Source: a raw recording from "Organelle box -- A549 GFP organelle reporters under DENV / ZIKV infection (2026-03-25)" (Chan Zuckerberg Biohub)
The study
Live A549 human lung adenocarcinoma cells, each well carrying one GFP-tagged organelle marker, are imaged in 3D every 6 h on a spinning-disk confocal in two uninfected wells, one Dengue-infected well and one Zika-infected well. The collection allows organelles and cell shape to be compared across these conditions.

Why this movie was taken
It is one of 18 uninfected control fields with this marker (well A1; the other control well is B1), not chosen for what it shows. Left panel: GFP-tagged NPM1, a nucleolus marker, as the archive's maximum projection, which may not span the cells' whole depth; shown reduced in size, with gamma 0.7 and fixed contrast, so the brightest parts can saturate. Right panel: label-free phase of the same field, one plane, reconstructed from brightfield. Scale 0.353 µm per pixel. Only 4 frames, at 0, 6, 12 and 18 h after the first frame; no virus was added to this well. Cells can move, divide or detach unseen between frames. No correction for bleaching, drift or focus was added. Fields of one well may overlap and are not independent replicates.

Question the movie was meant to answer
In uninfected cells, what do the NPM1 signal, the nuclei and the cell layer look like over 18 h, and does anything change, as a baseline for the infected wells?

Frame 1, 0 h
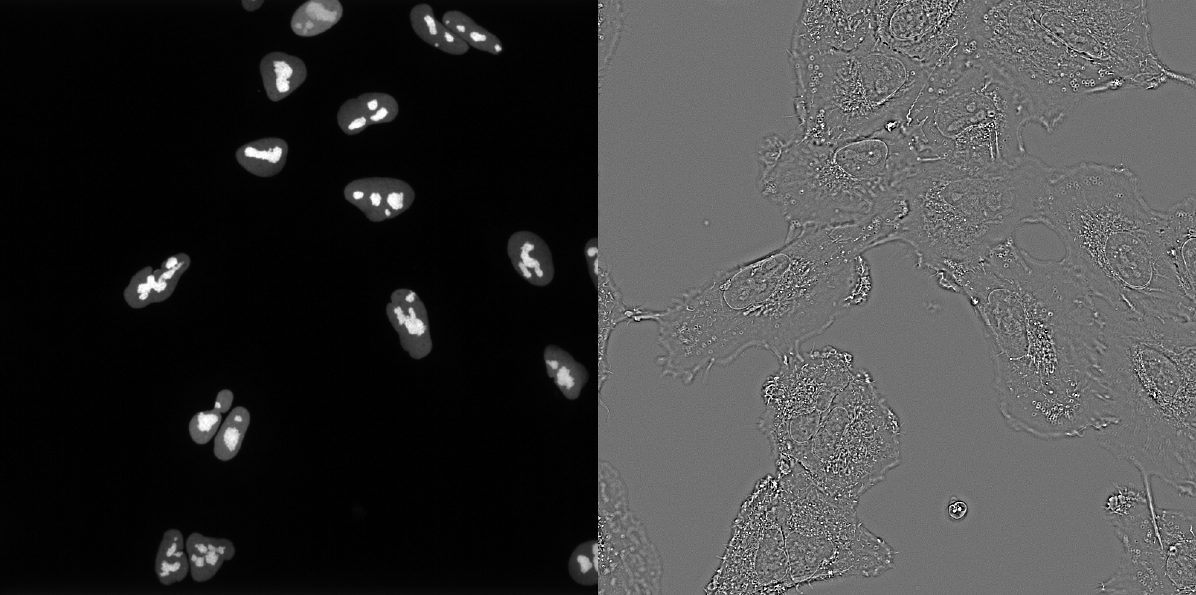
These A549 cells are in interphase and appear to be running active ribosome factories. NPM1 is the main scaffold of the nucleolus's outer granular component, where its pentamers bind rRNA and ribosomal proteins in a liquid-like condensate as pre-ribosomal subunits mature. It exchanges with a dilute nucleoplasmic pool, and in other work, blocking rRNA synthesis rounds nucleoli and releases NPM1 into the nucleoplasm. Flavivirus capsid proteins are also reported to enter nucleoli, so this untreated well sets how much nucleolar shape and NPM1 partitioning vary without virus.

Here NPM1 is concentrated in one to several lobed, irregular nucleoli per nucleus, with a dimmer nucleoplasm and almost none in the cytoplasm, as expected when rRNA production is ongoing, though shape alone does not measure it. The cells already differ: one nucleus at the upper edge has a brighter nucleoplasm and weaker nucleolar contrast, perhaps from higher expression or recent mitotic exit. Several nuclei are indented, and one abuts a small nuclear lobe or micronucleus-like body with its own NPM1 focus, plausible in an aneuploid cancer line.

The cells are flat and adherent, with granular cytoplasm and spread margins, forming a sub-confluent sheet with room to migrate and divide. No nucleus shows the dispersed NPM1 of a rounded mitotic cell.

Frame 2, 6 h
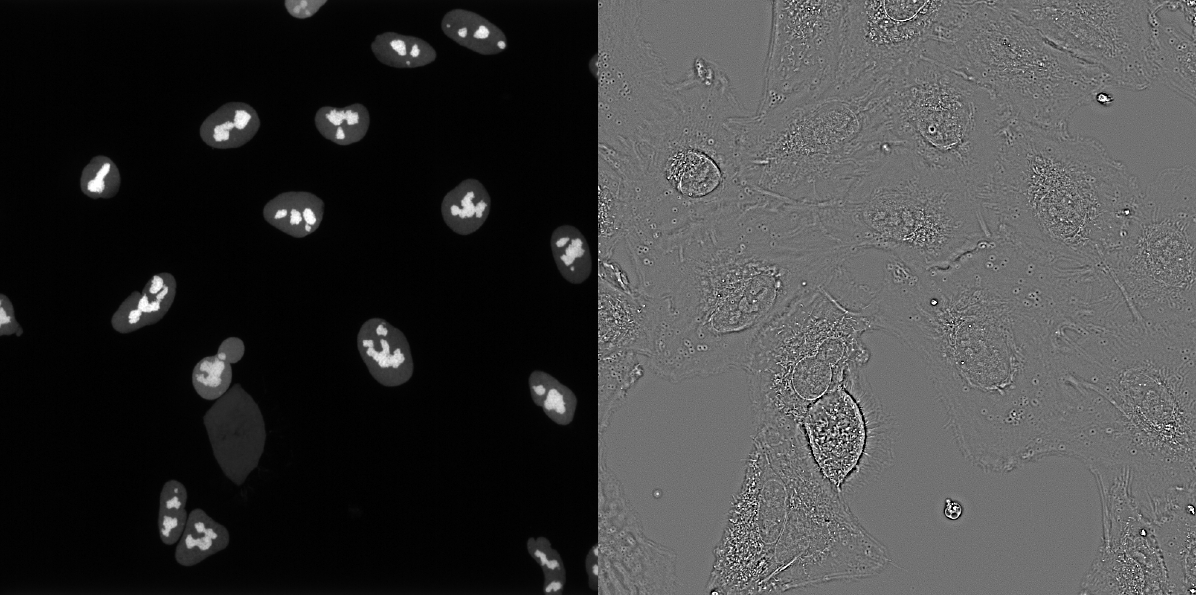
One cell has probably entered mitosis: the neighbour of the nucleus with the small lobe has lost its nucleoli, and NPM1 now fills its whole body at a dim, even level. In phase it is compact and refractile, with fine retraction fibres along one side. In other work, CDK1 stops rRNA synthesis and phosphorylates NPM1, dissolving the condensate, and envelope breakdown mixes it with cytoplasm. No chromosome plate is resolved, so the stage is unclear and early death is not fully excluded.

The adjacent nucleus has rounded and its lobe has swollen into a smooth sphere, with the NPM1 focus at their junction. This favours a nuclear bleb or closely attached micronucleus, perhaps from a weakened lamina.

Elsewhere nucleoli persist; one nucleus shifted yet kept its row of nucleoli, suggesting slow remodelling. The cells have spread and migrated into much of the open space, thinning their margins. A compact, partly rounded cell at upper left retains its nucleolus.

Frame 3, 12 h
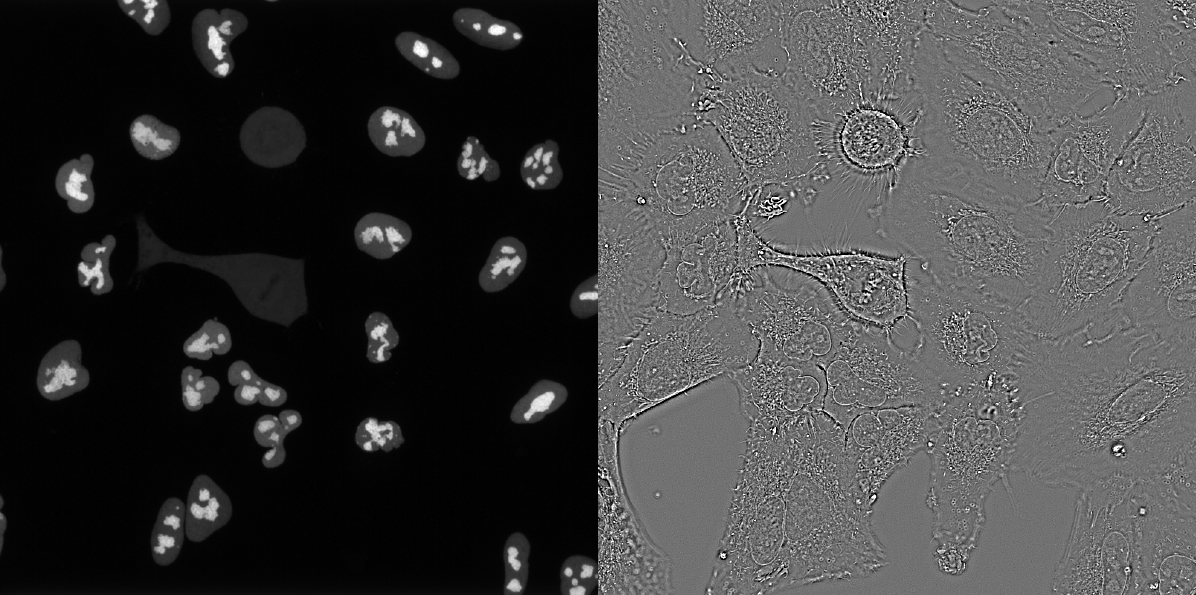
Cells are passing through mitosis, and many are probably back in interphase. NPM1-labelled nuclei rise from 19, plus one mitotic cell, to about 26, plus two mitotic cells. That is too many for one division, though migration across the field edges may contribute. The 6 h mitotic cell is gone; four lobed nuclei with nucleoli now cluster near its place and that of the blebbed nucleus. All four share the brighter nucleoplasm and weaker nucleolar contrast that set the earlier pair apart (nucleoli about 3 times the nucleoplasm, against a field median near 5). This inherited-looking NPM1 pattern makes them probable daughters of both cells, but 6 h gaps hide the lineage, and the bleb's fate is unknown. It favours mitosis over death for the earlier cell.

Two other cells now have NPM1 throughout the cell and no nucleoli. One is round with retraction fibres; the other keeps a long tail, and its NPM1 is excluded from a narrow bar, probably a metaphase plate seen edge-on.

Small NPM1 foci beside irregular nucleoli in some nuclei may be prenucleolar bodies. Deep lobing could reflect envelopes reforming around uneven chromosome masses, or aneuploidy, so lobed nuclei belong in this uninfected baseline.

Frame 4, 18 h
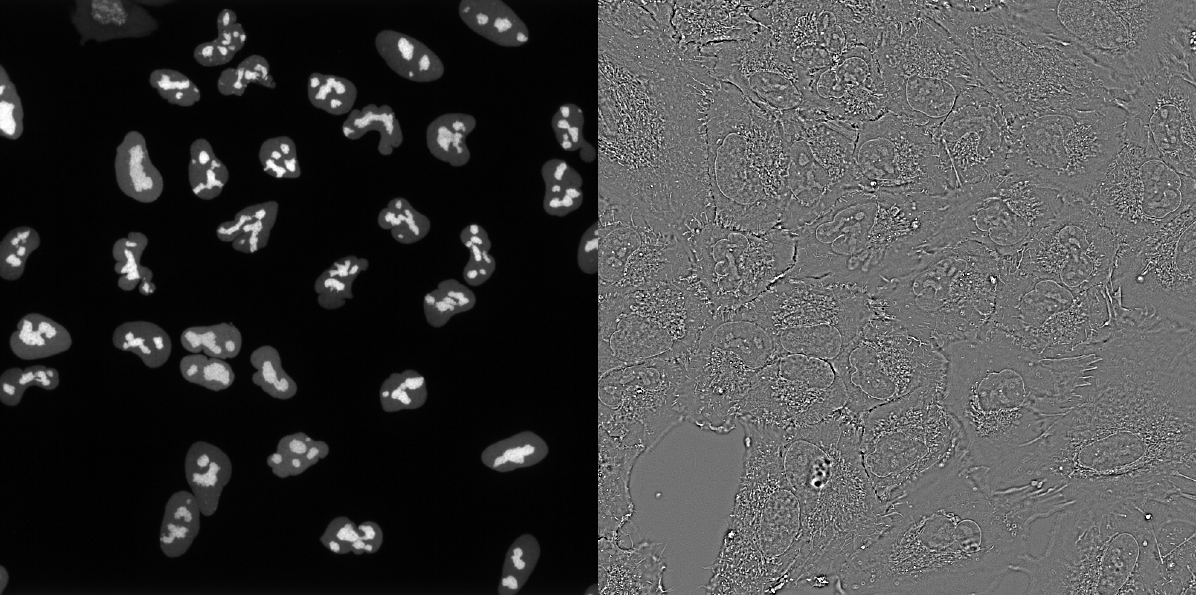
The cells finish dividing and rebuild their ribosome factories as they close the sheet. Both mitotic cells from 12 h have been replaced by flat interphase cells. Two nuclei with several nucleoli lie near the rounded cell's place, and two more near the plate-bearing cell's; these are plausible daughters, though none was followed. NPM1-labelled nuclei rise to roughly 37, so unseen divisions or migration must add to these two.

The four clustered nuclei are still recognisable by their brighter nucleoplasm and low nucleolar contrast. Three now look fuller and smoother, with some nucleoli merged into larger bodies, while the fourth stays scalloped with several separate nucleoli. This fits nuclear expansion and nucleolar fusion in G1, at different paces. A deeply lobed nucleus to their upper left kept its shape and now shows a small attached lobe with its own NPM1, so lobing also persists in interphase.

At the upper edge, one spread cell has dim NPM1 in its cytoplasm and mottled NPM1 in its nucleus. It is probably leaving mitosis, re-importing NPM1 into a re-formed nucleus before whole nucleoli assemble. In other uninfected fields, this pattern appears in adjacent pairs of cells that look like new daughters, and here a second dim cell body beside it is cut by the field edge. Envelope rupture is less likely but not excluded. Elsewhere NPM1 stays nucleolar, the uninfected baseline, and one large gap remains.

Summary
NPM1 condenses with maturing pre-ribosomal subunits in the nucleolus's granular component. In other work, mitotic CDK1 shuts down rRNA synthesis (PMC4449194) and NPM1 disperses, and nucleoli reform as daughters re-enter G1. At 0 h all visible cells are in interphase, with bright, irregular nucleoli, dimmer nucleoplasm and almost no cytoplasmic NPM1. At 6 h one compact cell has lost its nucleoli and fills evenly with NPM1, probably in mitosis, while its neighbour's nuclear lobe has swollen. At 12 h a round cell and a tailed cell show the same dispersal, the latter with a probable metaphase plate. Four lobed nuclei lie near the 6 h cell's place and share that earlier pair's low nucleolar contrast, so they are probably daughters of both cells. By 18 h nucleolated interphase cells occupy both mitotic sites, and a spread cell at the upper edge is probably leaving mitosis. Visible nuclei rise from about 18 to 37 through division and perhaps immigration. Meanwhile the cells spread, migrate and nearly close the sheet. Some interphase nuclei keep recognisable nucleolar patterns between frames, suggesting slow remodelling.

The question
Partly answered. All four frames show the interphase baseline: NPM1 stays nucleolar, and nucleolar number and shape vary widely. The 6 and 12 h frames show that whole-cell NPM1 dispersal occurs without virus, probably in mitosis. Cytoplasmic NPM1 with a mottled nucleus, seen once here at 18 h, recurs in paired cells of other control fields and so also belongs to the baseline, probably as mitotic exit. The median nucleolar-to-nucleoplasmic ratio is about 6 at 0 and 6 h and about 5 later, but three other control fields show no shared fall. Nuclei become more numerous while the sheet fills, and here more often lobed. Infected wells should therefore be compared at matched time and density, with mitotic and newly divided cells separated. One field with 6 h gaps cannot give division rates, lineages or the baseline's spread. Maximum projection and some saturation, under 5% of nucleolar signal and mostly early, make NPM1 partitioning approximate.

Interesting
1. Lobed, crescent or budded nuclei become commoner here at 12 and 18 h: strongly indented nuclei go from almost none to about a quarter. Three other control fields show no consistent rise, and two had such nuclei at 0 h, so this may reflect which cells divided in this field. In one of them, lobed nuclei with many NPM1 foci appear beside the earlier site of a plate-bearing cell, suggesting lobing can arise at mitotic exit. Missegregation, a weak lamina, crowding or light stress could contribute; strong illumination disturbs mitosis in other human cells (PMC10620154). Film H2B and lamin markers every few minutes at several light doses and densities.

2. The cell with the probable metaphase plate at 12 h keeps a long tail, unlike the round mitotic cell beside it. A plate-bearing cell with a tail also appears in another control field, so this may be a recurrent way for these cells to divide. Persistent adhesion may let them divide without full rounding, perhaps preserving position. Confidence is moderate, as each was seen in one frame. Image DNA, tubulin and integrin adhesions through division, then perturb adhesion.

3. Two nuclei near the lower edge stay paired from 0 to 18 h, with no clear boundary between them in phase, and their combined area grows about 1.5-fold. They may share one binucleate cell that grows without dividing, perhaps after failed cytokinesis; two close neighbours remain possible. Confidence is low. Test with a membrane label, DNA content and an EdU or FUCCI cell-cycle readout.

